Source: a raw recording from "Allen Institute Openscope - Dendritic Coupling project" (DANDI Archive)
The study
Awake head-fixed mice, free to run on a wheel, watch Gabor-patch sequences and natural movies while a dual-beam two-photon mesoscope images two depths of visual cortex at once. The project asks whether coupling between apical dendrites and somata depends on how well visual input matches predictions.

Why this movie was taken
It is one of many recordings and was not chosen for what it shows; it may be uneventful. Female mouse 647715 (Rbp4-Cre;Camk2a-tTA;Ai93, 140 days), primary visual cortex, GCaMP6f in layer 5 pyramidal neurons; brightening reports calcium rises. Left: nominal depth 20 µm, aimed at apical dendrites. Right: 350 µm, aimed at cell bodies. Contrast is fixed but set separately per panel; a bright cell can ghost at the same spot in the other panel (crosstalk). Familiar 9 s movies play forward: 'Touch of Evil' 0.7-9.7 and 10.7-19.7 s, 'worms' 20.7-29.7 and 30.7-39.6 s, with 1 s blanks between. Recorded running speed is 0 cm/s throughout. Acquired at 6.8 Hz; 2 raw frames averaged per frame, then smoothing (stronger on the right) and a 3-frame running mean, so brief events are blurred. Motion-corrected by the authors; no bleaching correction. Scale not recorded; orientation may be rotated or mirrored.

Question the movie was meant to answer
Does calcium signal change in either plane during the movies and blanks, where and when, and do the two planes change together?

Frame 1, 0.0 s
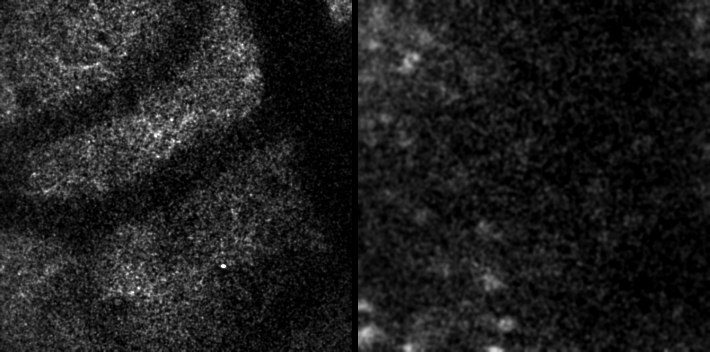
Layer 5 pyramidal neurons span the cortex. Their somata sit deep and send an apical dendrite up to layer 1, where it branches into a tuft. In other work, feedback from higher areas is known to reach these tufts, while much of the feedforward drive arrives near the soma. Somatic spikes can propagate back up the trunk, and strong tuft input can trigger dendritic calcium spikes that promote bursting. Either can raise calcium, which GCaMP6f reports within fractions of a second. The experiment asks whether tufts and somata rise together as familiar, predictable movies play to a stationary mouse.

Just before the first clip, the system looks mostly quiet, although a single frame cannot separate resting fluorescence from activity. In the superficial plane, fine processes form a dim, grainy mesh with a few brighter segments and puncta, probably tuft branches. Broad dark lanes divide the mesh, probably pial vessels that exclude dendrites and absorb light. In the deep plane, only a few soma-sized bodies stand out, clustered toward one side. One resembles a ring, as expected when GCaMP is kept out of the nucleus. The dark remainder may hold silent, weakly labelled or vessel-shadowed cells. No dendrite can be traced to its soma here.

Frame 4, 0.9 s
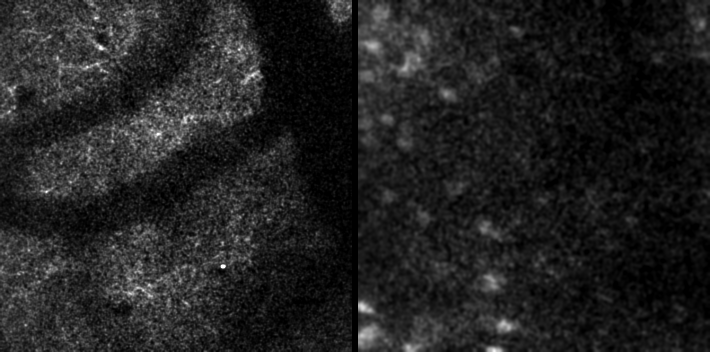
A small subset of layer 5 neurons raises calcium in both compartments around the start of the first clip, while a diffuse glow also begins to build across the labelled tissue. In the deep plane, one soma barely visible at 0.0 s emerges by 0.6 s and is about twice as bright by 0.9 s. A few cells in the nearby cluster brighten more modestly. In the superficial plane, a few short branches, including one beside a broad vessel lane, now stand out from the mesh, probably because calcium rose in individual tufts rather than across all of them.

The brightened branches have no matching spots in the deep plane, so they are not ghosts of deep cells. The planes therefore change at about the same time, but not demonstrably in the same neurons. Once the overlap of averaged frames is allowed for, most of the clear soma's rise falls at about 0.9 s, just after the clip starts at 0.7 s. That suits a visual onset response, although one onset cannot exclude spontaneous activity. Part of the branches' sharper appearance may be reduced noise after the opening frame.

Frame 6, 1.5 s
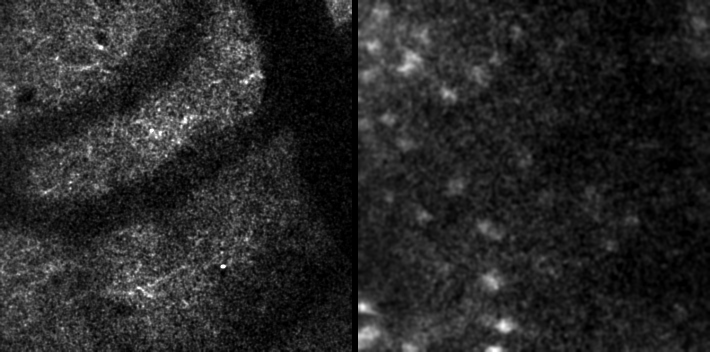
Fluorescence rises diffusely in both planes as the clip gets under way, and some layer 5 neurons climb well above that glow. The tuft tissue and the vessel lanes brighten by similar amounts through 1.5 s. In-focus dendrites are absent from the lanes, so much of the glow is probably out-of-focus or scattered light from many active processes. It can make faint cells look newly active. In the deep plane, a soma beside the upper cluster strengthens by 1.2 s and persists at 1.5 s, and one in the lower cluster gains more than the glow can explain, so these two probably raised calcium. Different cells may be driven by different parts of the scene, though ongoing spontaneous firing would look similar.

In the superficial plane, puncta between two vessel lanes brighten by 1.2 s and sharpen by 1.5 s, and a long, thin process, probably a tuft branch, becomes distinct only at 1.5 s. Neither has a matching deep spot, which argues against crosstalk. Both planes change within the same second, but a shared glow is weak evidence that any soma and tuft belong to one neuron.

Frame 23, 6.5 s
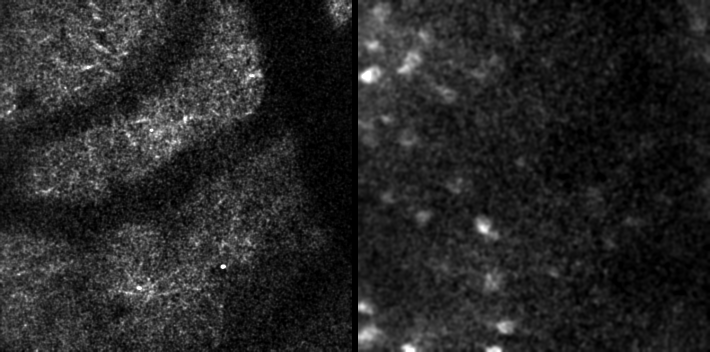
Layer 5 neurons now produce discrete calcium events, and the planes coincide in one event but not in later ones. Several superficial processes beyond the lower vessel light up together, including a forked branch and thin branches to one side of it; they peak near 3.0 s and are nearly gone by 3.8 s. One soma at the outer corner of the upper cluster flares with them, peaks near 3.5 s and nears its earlier level by 4.7 s. Separate branches flashing as one fit a dendritic or back-propagating spike. In other work, branches of one layer 5 tuft nearly always light together, and tuft events nearly always accompany somatic ones [PMC6974354], but timing alone cannot make this soma the parent cell. The surrounding mesh does not change with the flare, which favours calcium over a focus shift.

Two other somata rise sharply by 5.6 s: a central one peaks near 5.9 s and one at the cluster's edge near 6.2 s, still high at 6.5 s. A soma cut by the field edge also climbs. No comparably strong tuft event accompanies them; their tufts may be unsampled, or their spikes may have faded before reaching layer 1. Scene content or spontaneous bursting could explain the staggered timing.

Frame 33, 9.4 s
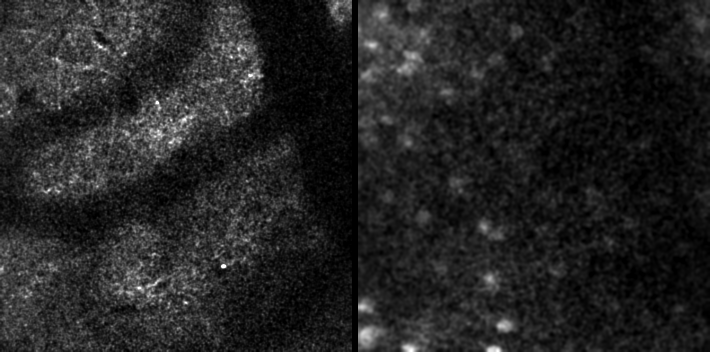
The two active layer 5 somata return toward rest late in the clip, while two cells cut by the field edge have events of their own. The cluster-edge soma, past its peak, drops sharply by 7.1 s and nearly merges with its surroundings by 8.0 s. The central soma declines more gradually until about 8.6 s, leaving it dim beside a fainter neighbouring profile. Both cells are probably clearing calcium after a burst; the central cell's decline outlasts the blurring from averaging and typical GCaMP6f decay, so its firing may have tapered rather than stopped abruptly. Meanwhile one edge soma crests near 6.8-7.1 s and sinks slowly, and another rises near 8.0-8.3 s, probably brief firing in cells only partly in view.

The tufts do not follow this sequence. Puncta between the vessels look brighter from 8.6 s, and a short branch beyond the lower vessel is distinct at 9.4 s. Local calcium entry could explain both, but the small dark gap near the upper branches has re-emerged since 7.1 s, so a slight focus shift may contribute. The planes therefore diverge here, although these somata's own tufts may lie outside the sampled plane.

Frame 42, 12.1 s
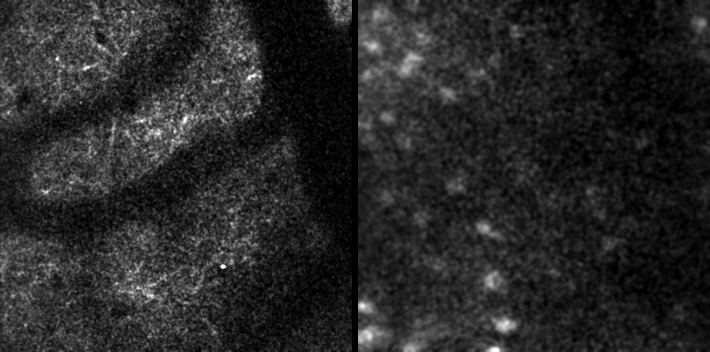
One isolated layer 5 soma bursts just after the clip's second showing begins, while the tufts stay quiet through the blank. The soma, far from the main cluster, appears by 10.6 s in the averaged frames, peaks at 11.2 s and decays by 12.1 s. Allowing for the averaging, its rise falls a few tenths of a second after the 10.7 s restart. That latency suits a visual response, but the cell stayed dark when the same clip first began, so a simple response to clip onset is unlikely. Spontaneous firing remains possible.

Diffuse fluorescence behaves differently: it is near a low in both planes at 10.0-10.3 s and climbs by 12.1 s, as if many out-of-focus processes became more active together. In the tuft plane, the branches in the upper tissue show no transient at 10.3-10.6 s beyond the grainy mesh, and only a thin process between the vessels stands out at 12.1 s. A dark spot emerging nearby suggests that focus may contribute. The flaring soma lies beneath a vessel shadow in the tuft plane, so its tuft could not be judged there, and no tuft-soma pair is shown.

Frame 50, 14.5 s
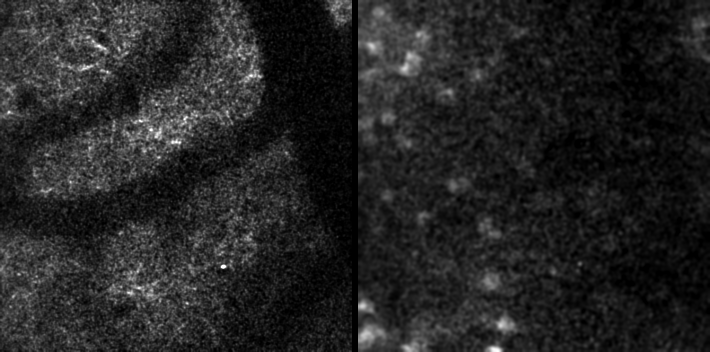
Layer 5 activity eases, with no new somatic flare as the second showing continues, and diffuse fluorescence falls in both planes by 14.5 s. A central soma still elevated at 12.1 s dims through 13.6 s and is no brighter than its neighbouring profile by 14.2 s, probably because firing has tapered and calcium is being cleared. Other somata hold or only flicker.

The tufts change more, but piecemeal. Beyond the lower vessel, a thin oblique process stands out at 12.4-13.0 s and fades by 13.6 s, a time course that fits a brief local calcium rise. By 14.5 s, branches beside the dark gap in the upper tissue and a few puncta between the vessels are sharper, while the long thin process there has faded. Such opposite changes could be separate dendrites gaining and losing calcium, with a small depth shift also possible. The shared dimming is spread over the tissue rather than carried by matched cells, so it may reflect fewer active processes above and below focus; it does not show tuft-soma coupling.

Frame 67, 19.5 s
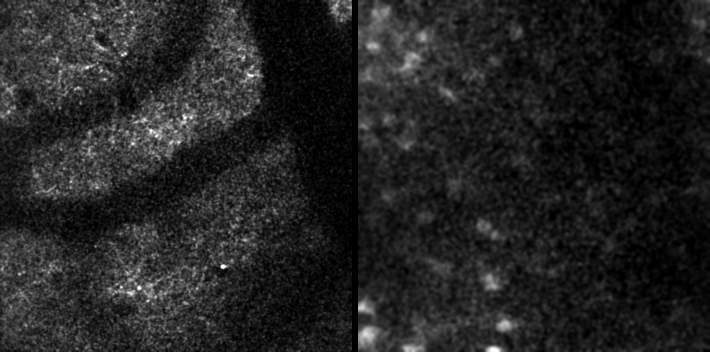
Layer 5 somata resume discrete calcium events in the second half of the showing, and one repeats its timing from the first. The soma cut by the field edge flares by 15.4 s, stays high at 16.2 s and declines by 17.1 s. A second edge soma is high from about 16.8 to 17.4 s and subsides by 18.6 s; it rose at nearly the same point of the first showing, a little over 6 s into the clip, so scene content may drive it. By 17.7 s an isolated soma beyond the upper cluster flares sharply, along with the cluster-edge cell that burst near 6.2 s, though later in the clip this time. Both are weaker by 18.6 s, as after brief bursts.

Around 17.7 s the tufts also brighten in places: puncta between the vessels, and branches and a thin oblique process beyond the lower vessel, partly fading by 18.6 s. Diffuse fluorescence steps up and down in both planes over the same few frames. The planes therefore overlap in time, perhaps through shared scene-driven or spontaneous input, but the shared glow means some of the overlap need not come from connected tufts and somata. The dark gap in the upper tissue persists throughout, making a large depth shift less likely.

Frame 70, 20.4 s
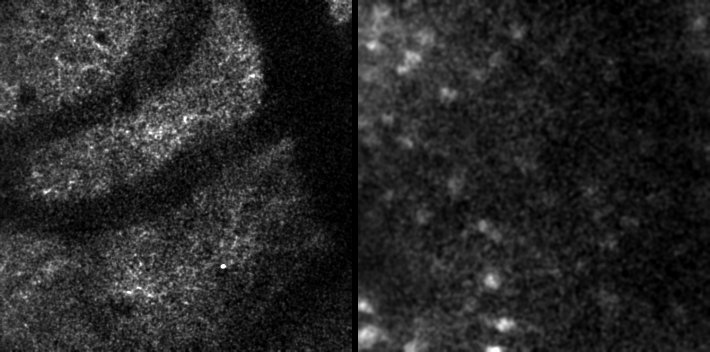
Layer 5 somata produce no discrete flare as the second showing ends and the blank begins at 19.7 s, but fluorescence rises broadly in both planes. The rise starts near 19.2 s, before the screen goes blank, and reaches a high by about 20.1 s, so the blank cannot have started it. A soma in the lower cluster gains more than this glow by 20.1 s, probably from a modest calcium rise. A faint central soma emerges by 19.8 s and looks ring-like by 20.1 s, and the isolated soma beyond the upper cluster changes from a streak to a broader, two-lobed profile. In cells this dim, noise or a small depth shift could reshape the outline, so little firing can be inferred.

The tufts also change gradually: an oblique process beyond the lower vessel becomes visible from 19.8 s, branches near the upper dark gap sharpen, and puncta brighten at the far end of the strip between the vessels by 20.1 s. Modest local calcium entry is possible. The shared rise probably reflects many weakly active, out-of-focus processes. It is not a clear blank response and does not show tuft-soma coupling.

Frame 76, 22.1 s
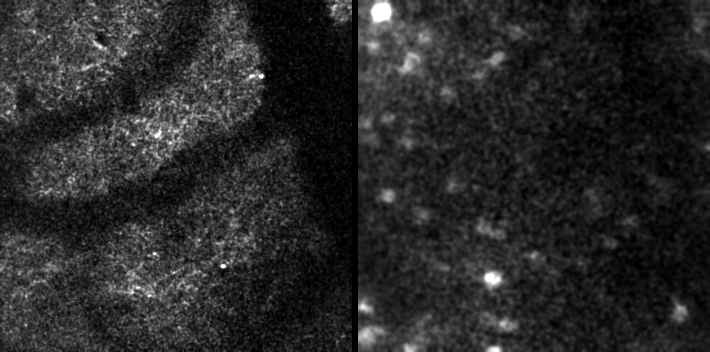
Several layer 5 neurons become active within about a second of each other, early in the first 'worms' showing, the broadest somatic event so far. Little changes at the 20.7 s switch itself. The soma at the outer corner of the upper cluster, which also flared near 3.2 s, is slightly brighter by 21.3 s, then flares by 21.6 s and stays high, probably from a strong burst. An isolated soma near the lower cluster climbs more gradually and is bright by 21.6 s. By 22.1 s several scattered somata join, including one near the edge and one far from either cluster. This delay exceeds typical visual cortical latency, favouring later scene content or spontaneous firing over a simple onset response.

Tuft calcium probably rises locally by 22.1 s: puncta at the vessel margin and within the strip between vessels sharpen. The forked branch that flashed with the corner soma near 3.0 s stays dark this time, which argues against their being one neuron, although somatic bursts do not always reach the tuft. Diffuse fluorescence also peaks in both planes around 22.1 s, and the deep flares can leave faint ghosts above, so the shared timing identifies no tuft-soma pair.

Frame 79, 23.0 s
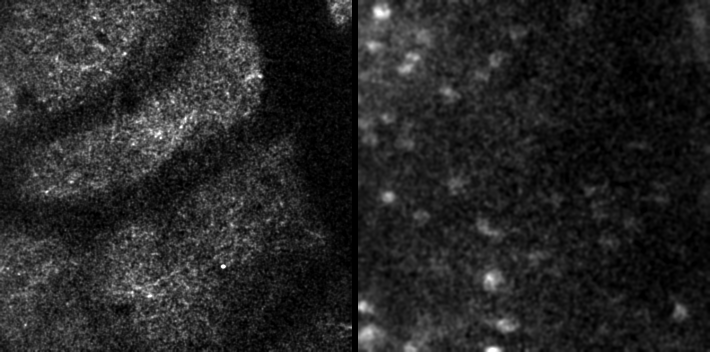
Calcium falls in the recently active layer 5 somata as the 'worms' clip continues, and diffuse fluorescence falls with it in both planes. The corner soma dims from 22.4 s and the isolated soma near the lower cluster from 22.7 s, probably as bursts end and calcium is cleared. Others run slightly later: one below the upper cluster and one far from either cluster peak around 22.7 s before weakening by 23.0 s. The staggered peaks suggest cells driven by different moments rather than one shared volley.

Most of the tuft mesh dims too, and the bright punctum at the vessel margin is nearly gone by 23.0 s, about a second after it appeared, as expected of a brief calcium transient. Against this fall, a few thin processes within the strip and one beyond the lower vessel sharpen by 23.0 s, perhaps from local synaptic or dendritic calcium entry, or simply because the haze over them has thinned. The isolated soma and a dimmer one above it become ring-like as their bright interiors fade, so a slight depth shift is also possible. The planes mainly decline together here, and the few brightening branches are weak evidence for decoupling.

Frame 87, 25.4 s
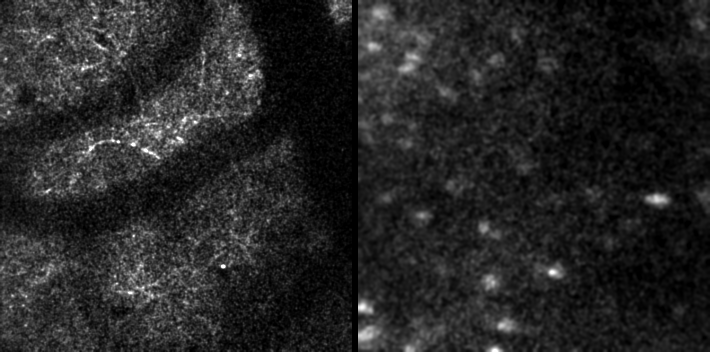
Layer 5 activity shifts to new cells about 3-5 s into the 'worms' clip, and both planes show strong calcium rises within the same second. In the deep plane, the corner soma finishes dimming by 23.9 s, while a soma in the sparse area beside the isolated one emerges. It climbs through 24.5 s and is still bright at 25.4 s, as expected if spikes keep arriving. A second, more distant soma is faint at 24.5 s and flares by 25.1 s, probably with a burst.

In the tufts, puncta multiply between the vessels from 24.5 s, and by 25.4 s a long arched branch lights along much of its length, with a straight segment farther along the same strip. Weaker brightening reaches a fork near the upper dark gap. Separate segments rising together, with little change in the mesh around them, favour calcium entry from a dendritic or back-propagating spike over a focus shift. The arch has no counterpart below, so it is not crosstalk. The flaring somata do leave faint ghosts above them, roughly a tenth of their own rise, but away from the arch. Timing alone cannot link arch and soma as one neuron.

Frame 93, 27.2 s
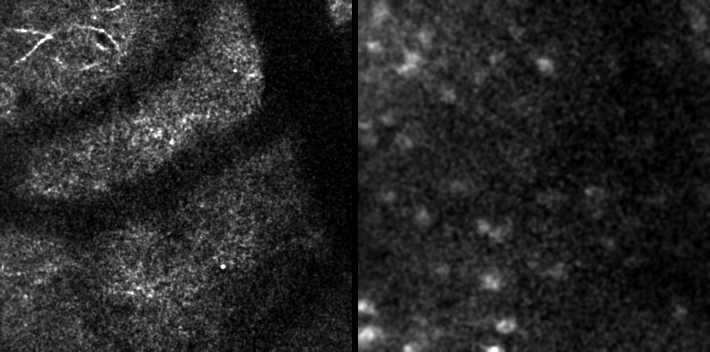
The layer 5 calcium events from the previous seconds end, and a new tuft event begins as a different soma brightens. The more distant soma fades steadily from 25.7 s and is almost gone by 27.2 s. The one beside the isolated cell peaks near 26.0 s, then falls to a faint profile by 26.9 s. Both probably stop bursting and clear calcium. A soma at the side of the field climbs gently instead, peaking near 26.6 s. The arched branch dims earlier and is no longer distinct by 26.3 s, as thin dendrites should if they clear calcium faster than somata.

By 27.2 s a forked branch in the upper tissue lights along its arms, with a curved process over the dark gap and a short segment beyond it, only faintly foreshadowed at 26.9 s. This is not the fork that flared near 3.0 s, which lies beyond the lower vessel; it brightened weakly while the arch was lit near 25.7 s. Such extended brightening fits a dendritic or back-propagating spike, and neighbouring tissue does not change with it. A soma beyond the upper cluster brightens then too, but its position matches no branch, and timing alone cannot pair them.

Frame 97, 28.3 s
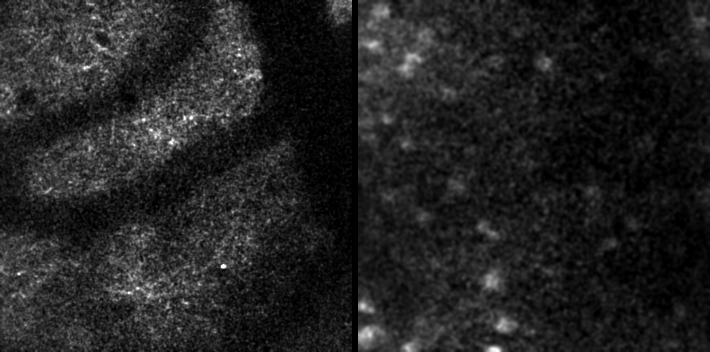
The layer 5 soma beyond the upper cluster passes its calcium peak, and the forked tuft branch completes a brief transient of its own. The soma is brightest around 27.5-27.8 s and fades stepwise by 28.3 s, probably after a short burst. The forked branch and the curved process stay high through 27.8 s and are nearly gone by 28.0 s. Averaging flattens the top of such an event and sharpens its apparent end. Allowing for that, the branches rise near 27.2 s, peak near 27.5 s and fall to about a quarter to a third of that height 0.3 s later, a decay well within reach of GCaMP6f in thin dendrites.

The fork, curve and segment brighten on an otherwise unchanged mesh, whereas a shift in depth should swap many structures at once. A dendritic or back-propagating spike is therefore the likelier reading. The upper dark gap does vary a little and the soma looks ring-like as it fades, so slight motion cannot be excluded. The soma outlasts the branches, as expected of a larger compartment with slower clearance or more firing, but the near-coincidence still does not show that they are one neuron.

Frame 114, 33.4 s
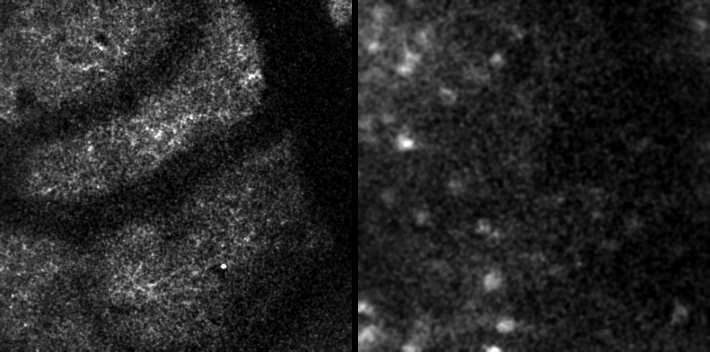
Layer 5 somata fire in succession across the blank, with no shared response to the clip's end or restart, and some repeat their timing from the first 'worms' showing. The isolated soma near the lower cluster flares strongly by 29.2 s, before the blank at 29.7 s, and dims through 30.7 s, probably clearing calcium after a burst. It flares again from 31.6 s, peaking near 31.9 s, about 1.2 s into the clip; its first-showing peak came at 1.4 s. A soma beside the upper cluster brightens by 32.5 s, within about 0.1 s of its earlier clip time, as does a fainter one to the side of the isolated cell. Such agreement favours scene-driven firing over spontaneous bursts. Another soma below the cluster flares by 33.4 s with no partner in the first showing, just as a cell far from both clusters reappears.

Tuft changes are weaker. Branches at the vessel margin sharpen by 32.5 s and persist, while beyond the lower vessel a short segment at 31.6 s gives way to other processes. Local calcium entry is possible, with some depth motion not excluded. No clear joint event links the planes.

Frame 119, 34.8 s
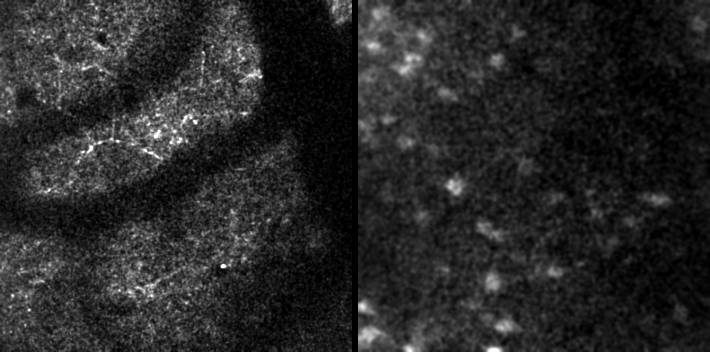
Layer 5 activity again reaches both planes 3-4 s into the 'worms' clip, closely repeating the first showing. The soma below the upper cluster clears its calcium by about 34.0 s, while a central soma rises by 34.2 s and stays bright through 34.8 s, probably from continued firing; it had no such event before. A weaker soma beside the isolated cell emerges by 34.2 s and a distant one by 34.8 s. These are the two cells active near 24-25 s, at similar clip times. In other work, mouse visual cortical neurons answer repeated movies with sparse, precisely timed episodes [PMC8397750], and scene-driven input is the simplest explanation here, though two showings remain few.

In the tufts, puncta between the vessels strengthen from 34.0 s, and the arched branch seen at 25.4 s begins to show at 34.5 s and lights along its length by 34.8 s. The straight segment farther along the strip returns with it, so the same multi-branch pattern recurs about half a second earlier in the clip. A dendritic or back-propagating spike driven by the scene could explain this, although other thin processes and the diffuse glow also rise. The arch lacks a counterpart below, arguing against crosstalk; its overlap with the somata does not make them one neuron.

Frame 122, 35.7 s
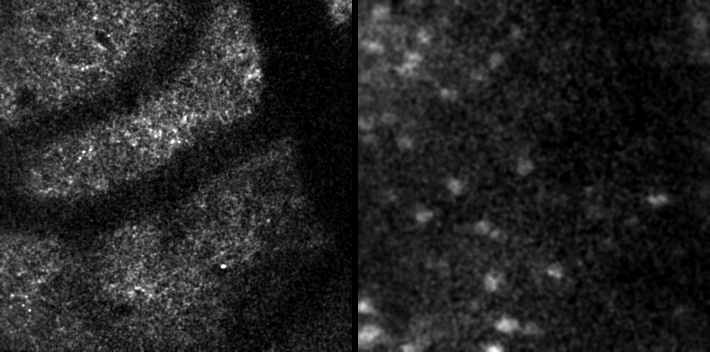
Layer 5 activity passes between somata as the 'worms' clip continues, while the arched tuft branch ends a brief calcium transient. The central soma dims from 35.1 s, probably as its firing tapers. The distant soma peaks near 35.4 s and remains bright at 35.7 s, as after a burst. Two others near the central cell climb modestly: one below it from about 35.4 s, and one off to its side that changes from a faint ring to a filled profile, so depth motion may add to its rise.

The arched branch stays high through 35.4 s, then is reduced to scattered puncta at 35.7 s, along with the straight segment farther along the same strip. The sudden end is partly made by the running mean: allowing for it, the arch ramps up over about 0.6 s, is near its top around 35.1-35.4 s and drops within the next 0.3 s. A short dendritic transient can do this, and a ramp is not what a single jump in depth would give. The return of the same set of segments as at 25.4 s also favours activity. The overlap with the somatic rises is still not proof of coupling, since no branch leads to any of these cells.

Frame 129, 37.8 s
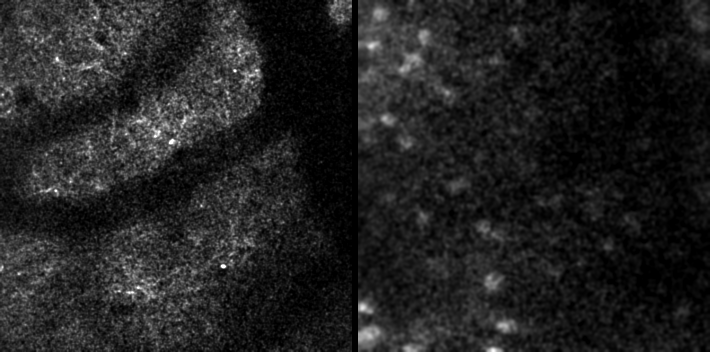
Several layer 5 somata finish their events about 5-6 s into the 'worms' clip, diffuse fluorescence falls in both planes, and one cell slowly becomes active. The distant soma fades at 36.0 s and is essentially gone by 36.3 s; the weaker one beside the isolated cell follows by 36.6 s, and the central cells dim more gradually. They are probably clearing calcium after bursts ended at different times. The soma below the central cell peaks last, near 36.3 s, within about 0.3 s of its peak in the first showing's clip time, so it joins the cells that seem tied to the scene. A soma below the upper cluster instead climbs in small steps from about 36.6 s and is clear by 37.8 s, as expected from a few added spikes.

In the tuft plane, the puncta chain between the vessels fades by 36.6 s, then thin processes and an intense punctum at the lower vessel margin are present by 37.2 s and persist. Local calcium entry or a small depth change could do this. The planes decline together between about 35.4 and 36.6 s, but mostly through the diffuse glow, which many out-of-focus processes share, so no tuft-soma pair is shown.

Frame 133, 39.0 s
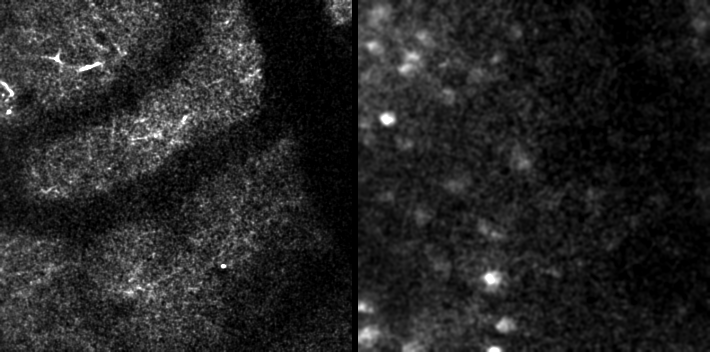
Layer 5 activity reaches both planes late in the 'worms' clip, with one soma rising before the tufts. The soma below the upper cluster goes from gradual climb to sharp flare by 38.4 s and stays bright, probably as a burst adds to its few earlier spikes; it rose more weakly near the end of the first showing too. The isolated soma near the lower cluster follows, bright by 38.7 s. It also flared about 8 s into the first showing, so this cell has now answered the same two moments of the clip twice, good support for scene-driven firing. A fainter soma between them emerges by 39.0 s.

In the upper tissue, a forked branch and a curved process at the edge brighten from 38.7 s and flare by 39.0 s, and short branches in the strip between the vessels light with them. This fork lies below the one seen at 27.2 s and is a different branch. It was already faintly in plane, and many separated segments rise together, so a dendritic or back-propagating spike in one or several tufts is likely. Neither flaring soma matches these branches in position, but the overlap does not identify a tuft-soma pair.

